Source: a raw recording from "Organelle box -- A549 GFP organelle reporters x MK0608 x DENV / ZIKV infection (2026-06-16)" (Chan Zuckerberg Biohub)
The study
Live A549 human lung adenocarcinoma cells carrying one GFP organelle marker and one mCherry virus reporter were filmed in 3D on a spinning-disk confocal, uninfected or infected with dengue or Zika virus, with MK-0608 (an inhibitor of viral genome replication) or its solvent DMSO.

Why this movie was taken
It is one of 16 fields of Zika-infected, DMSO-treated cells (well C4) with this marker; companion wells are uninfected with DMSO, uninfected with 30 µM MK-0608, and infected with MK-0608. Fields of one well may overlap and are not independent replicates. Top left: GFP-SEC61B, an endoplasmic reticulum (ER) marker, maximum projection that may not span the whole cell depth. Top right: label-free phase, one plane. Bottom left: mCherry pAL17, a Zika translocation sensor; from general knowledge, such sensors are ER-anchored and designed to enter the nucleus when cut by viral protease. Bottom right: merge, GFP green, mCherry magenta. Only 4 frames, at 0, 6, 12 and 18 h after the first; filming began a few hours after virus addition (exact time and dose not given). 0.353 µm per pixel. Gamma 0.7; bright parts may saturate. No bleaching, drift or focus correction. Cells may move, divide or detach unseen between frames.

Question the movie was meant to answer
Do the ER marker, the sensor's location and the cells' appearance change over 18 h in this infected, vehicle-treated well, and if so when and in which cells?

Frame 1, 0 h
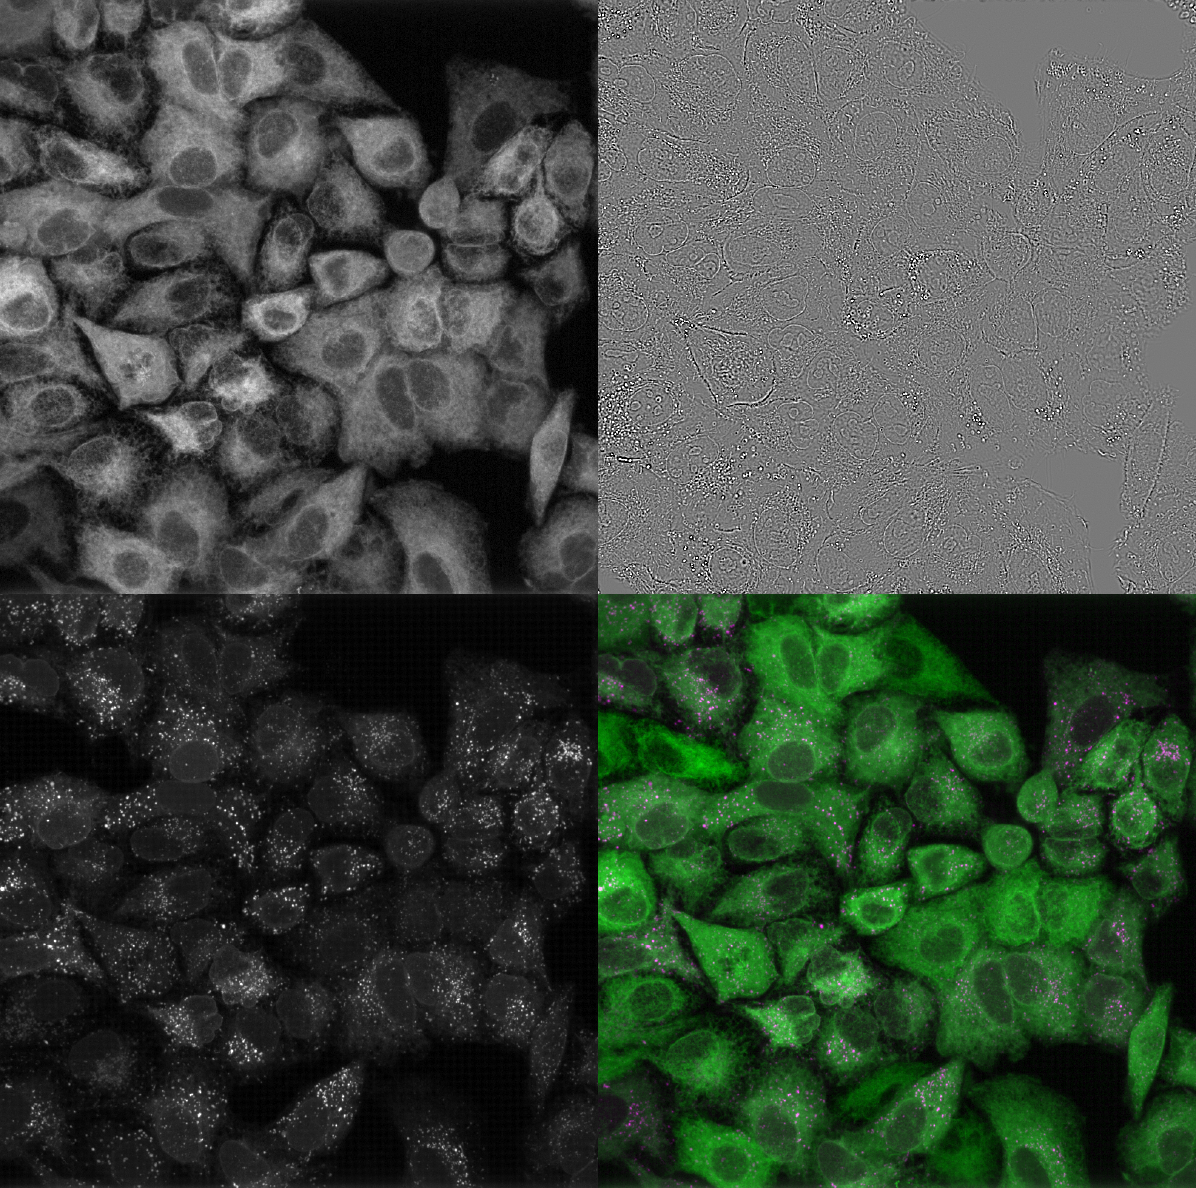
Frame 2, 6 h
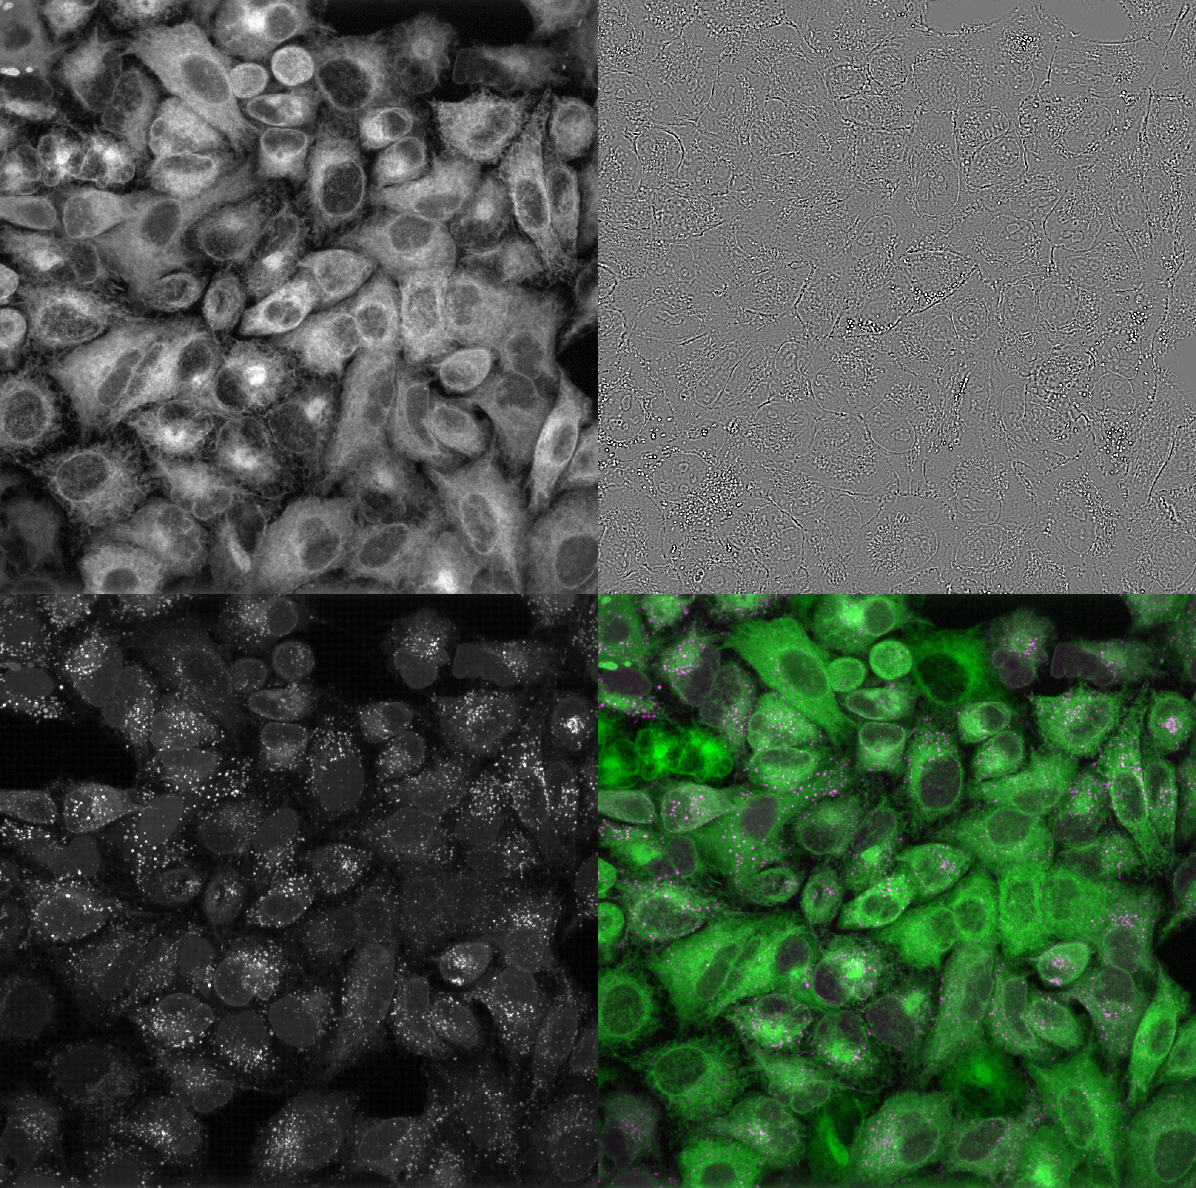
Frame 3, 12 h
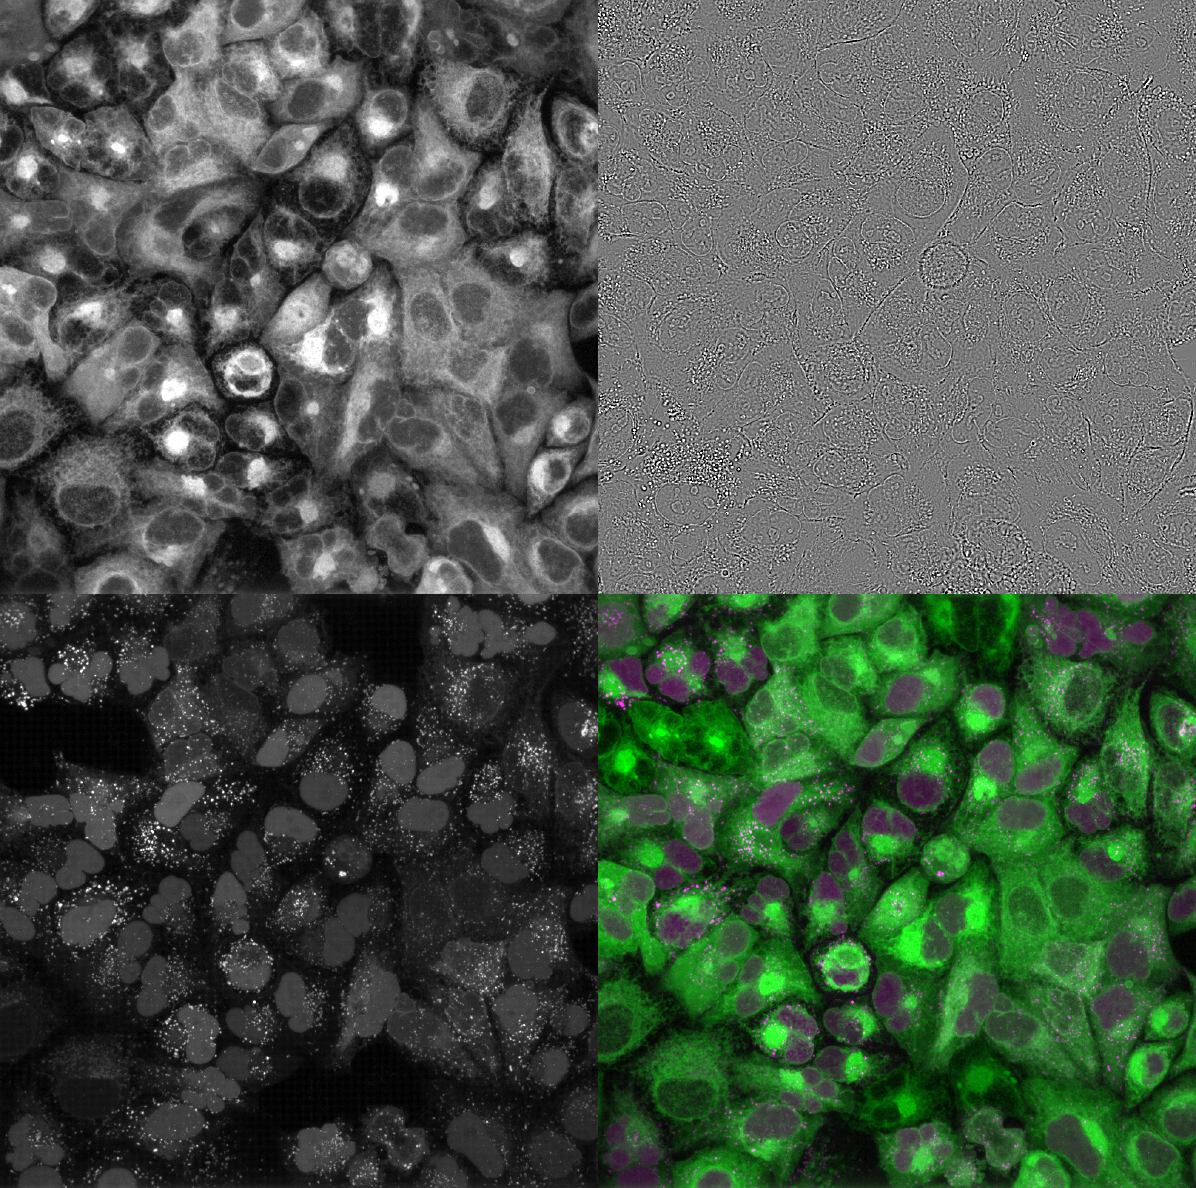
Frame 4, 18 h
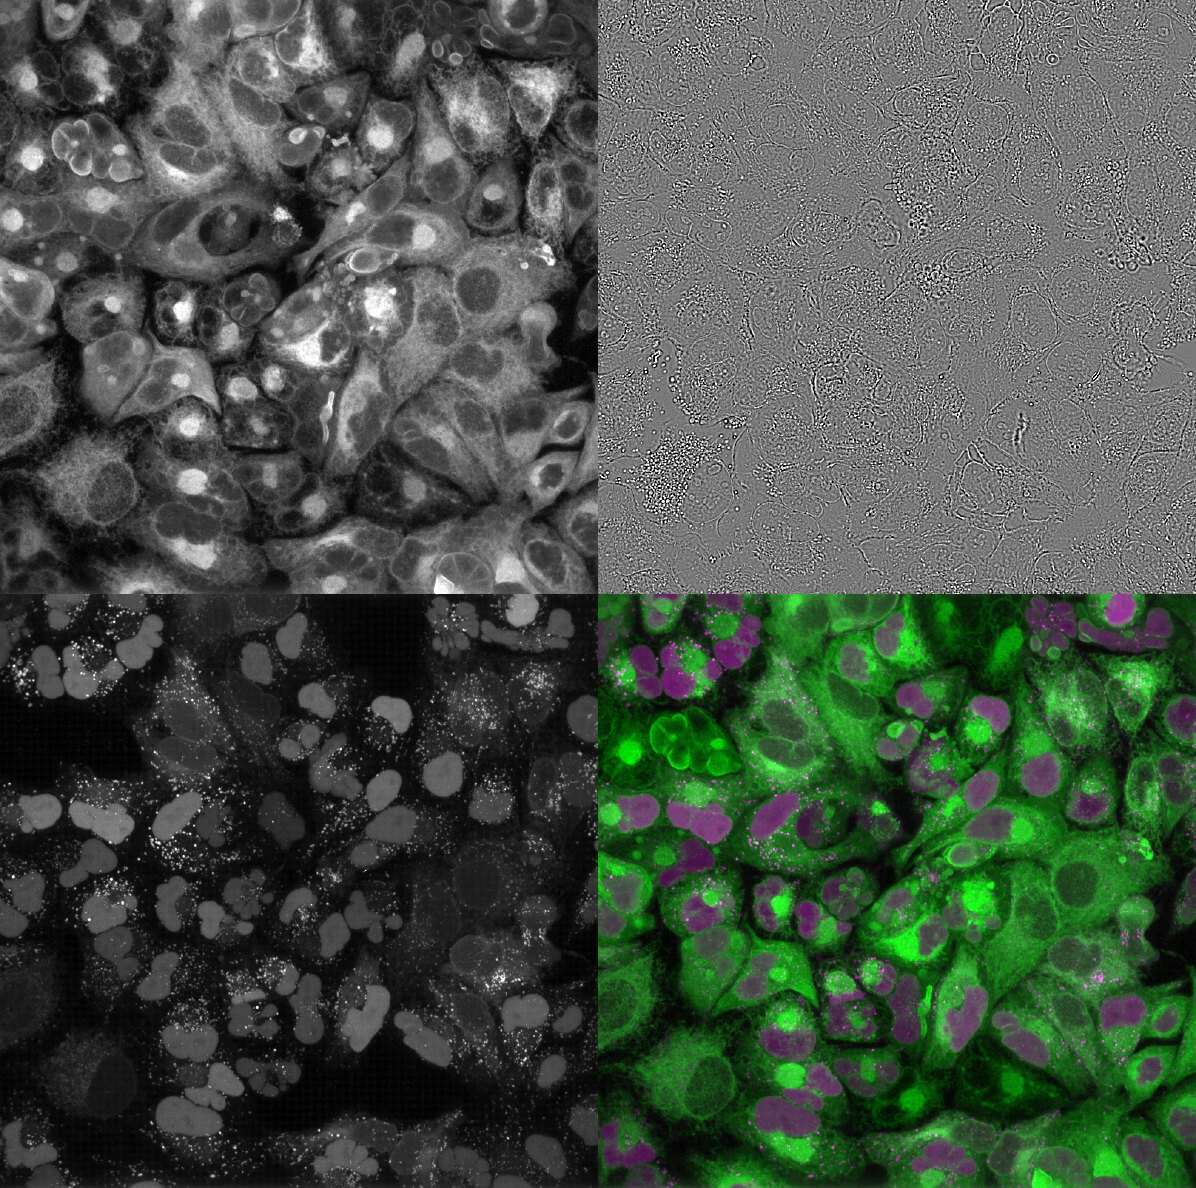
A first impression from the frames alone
ER collapse and nuclear lobing in cells with almost no sensor. Seen: these cells gather SEC61B into bright bodies by 6 h and have strongly lobed nuclei by 18 h, with almost no mCherry in nucleus, cytoplasm or puncta. Inference: ER collapse and lobing probably need neither sensor expression nor nuclear mCherry. This argues against a reporter artefact and means that counting nuclear mCherry underestimates infected cells. The cells can be followed as a group, not individually.

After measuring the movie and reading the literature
Zika-well cells lacking the sensor still collapse ER
In one Zika-infected well, 7 of 11 patches of cells with no detectable red infection sensor had gathered their endoplasmic reticulum into bright bodies by the last frame, against 0 of 7 such patches in control wells, so the sensor does not seem to be needed for this known change.

Two needed tests cannot be run: staining for viral antigen in these cells, and reading raw mCherry. What follows is morphology in one infected well.

Seen: at the left edge of C4_3, SEC61B-positive cells are empty in mCherry at every time point. Their signal (mean 0.0034-0.0044) matches empty background and is over tenfold below sensor-positive areas (0.050-0.073). They are reticular at 0 h; by 6 h three cells each hold a bright ER body, and the edge cell keeps it to 18 h. The lobing claim is weaker. Rimmed dark compartments are already there at 6 h, the 18 h clump may be a dying or overlapping cell, no DNA is shown, and such a clump appears in 1 of 7 null patches with bodies.

Count: scoring every sensor-null patch by eye, unblinded, 7 of 11 in infected DMSO fields have bodies at 18 h, against 0 of 5 uninfected and 0 of 2 with MK-0608. The positives come from three of four infected fields; C4_9 has one marginal patch without a body. A ring-contrast detector agrees: 16 peaks in null areas of infected fields at 12 h and 13 at 18 h, none in controls at those times.

Against: four of 11 infected patches lack a clear body. The uninfected field gives one null peak at 6 h. A cruder detector found null 'bodies' at 0 h and in both controls. D4_3 is a weak negative, because its sensor-positive cells do form bodies by 18 h.

Could processing produce it? GFP is a maximum projection, so rounded or overlapping cells can look bright, and bright peaks clip; that may explain the 18 h clump. It does not readily explain a persistent body or the difference from identically displayed controls. The black point could hide a trace of sensor.

Inferred: these cells lack the sensor, are infected, and build the usual replication compartment. Detectable sensor therefore seems unnecessary for ER gathering; GFP-SEC61B could still exaggerate it, and bystander stress is open. If body means infected, nuclear mCherry misses about 6% (13 of 227 peaks at 18 h), the same as the null share of cell area.

This is expected. PMC10754076 shows Zika gathering ER into perinuclear aggregates with NS proteins and dsRNA in cells with an ER marker, and PMC13288479 shows one-sided clusters in A549. What remains new is the within-field comparison. An earlier collapse in null cells passes 2 of 9 uncorrected tests, both in C4_3, and is unlikely. The record has no paper.

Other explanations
1. Trace sensor below the display black point (5-10%): target is at empty-field level, at least 10-fold below the positive median; raw data needed.
2. Sensor lost during infection (<3%): absent already at 0 h in the target, and null cells exist in the uninfected well. Loss before the first frame is not excluded.
3. GFP-SEC61B overexpression, virus-independent, as sole cause (<5%): 0 of 5 uninfected null patches have bodies. It could still exaggerate the body.
4. Bystander stress rather than infection (5-8%): not excluded without antigen.
5. Rounding, overlap or cell death seen in maximum projection: could make a bright spot or the 18 h clump; less likely for a body kept over 6-18 h in a flat edge cell, or for 7 of 11 against 0 of 7 patches.

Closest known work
Nearest: PMC10754076 (opened in passages). Zika-infected cells with an ER mNeonGreen marker form perinuclear ER aggregates with NS proteins and dsRNA, rising from 16 hpi, followed live. Same: ER concentration, live. Differs: HeLa in the live figure, other ER marker; the passages mention no protease sensor. It thus already indicates that no sensor is needed. Left as new: only the side-by-side of sensor-null and sensor-positive cells in one A549 field.
PMC13288479 (opened in passages): Zika and West Nile replication vesicles, with ER marker calnexin, cluster on one side of the nucleus in A549. Same cell line and position; fixed and stained. No nuclear lobing found in the passages read.
PMC9640912 (opened in passages): ER-anchored cleavable reporter; dengue output unchanged in reporter cells. Same sensor logic; reporter-null cells not addressed in the passages read.
PMC10766649 (opened in passages): SUN2 and flavivirus replication; no relevant nuclear-shape passage found.
PMC7851548 (tried, a check, unavailable): may discuss reporter-negative cells.
PMC13517270 (abstract only): Zika NS3 drives a compartment-like structure.

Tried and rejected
The first body detector (local-median ratio) counted 23-51 bodies in sensor-positive areas of the uninfected field, so it was replaced by the ring-contrast detector; its null-area counts are reported above because they go against the reading. Some crops in checks had x and y swapped, and the fourth A4_7 crop in a check missed its cell; a check replaces them with every null patch at 12 and 18 h. The ring detector ignores a 24-pixel border, so it misses some edge cells. No lobing score was attempted: no DNA channel, and some uninfected nuclei look multi-lobed. A folder 'other7' that I had not opened was left unread, to stay within the five-movie limit.

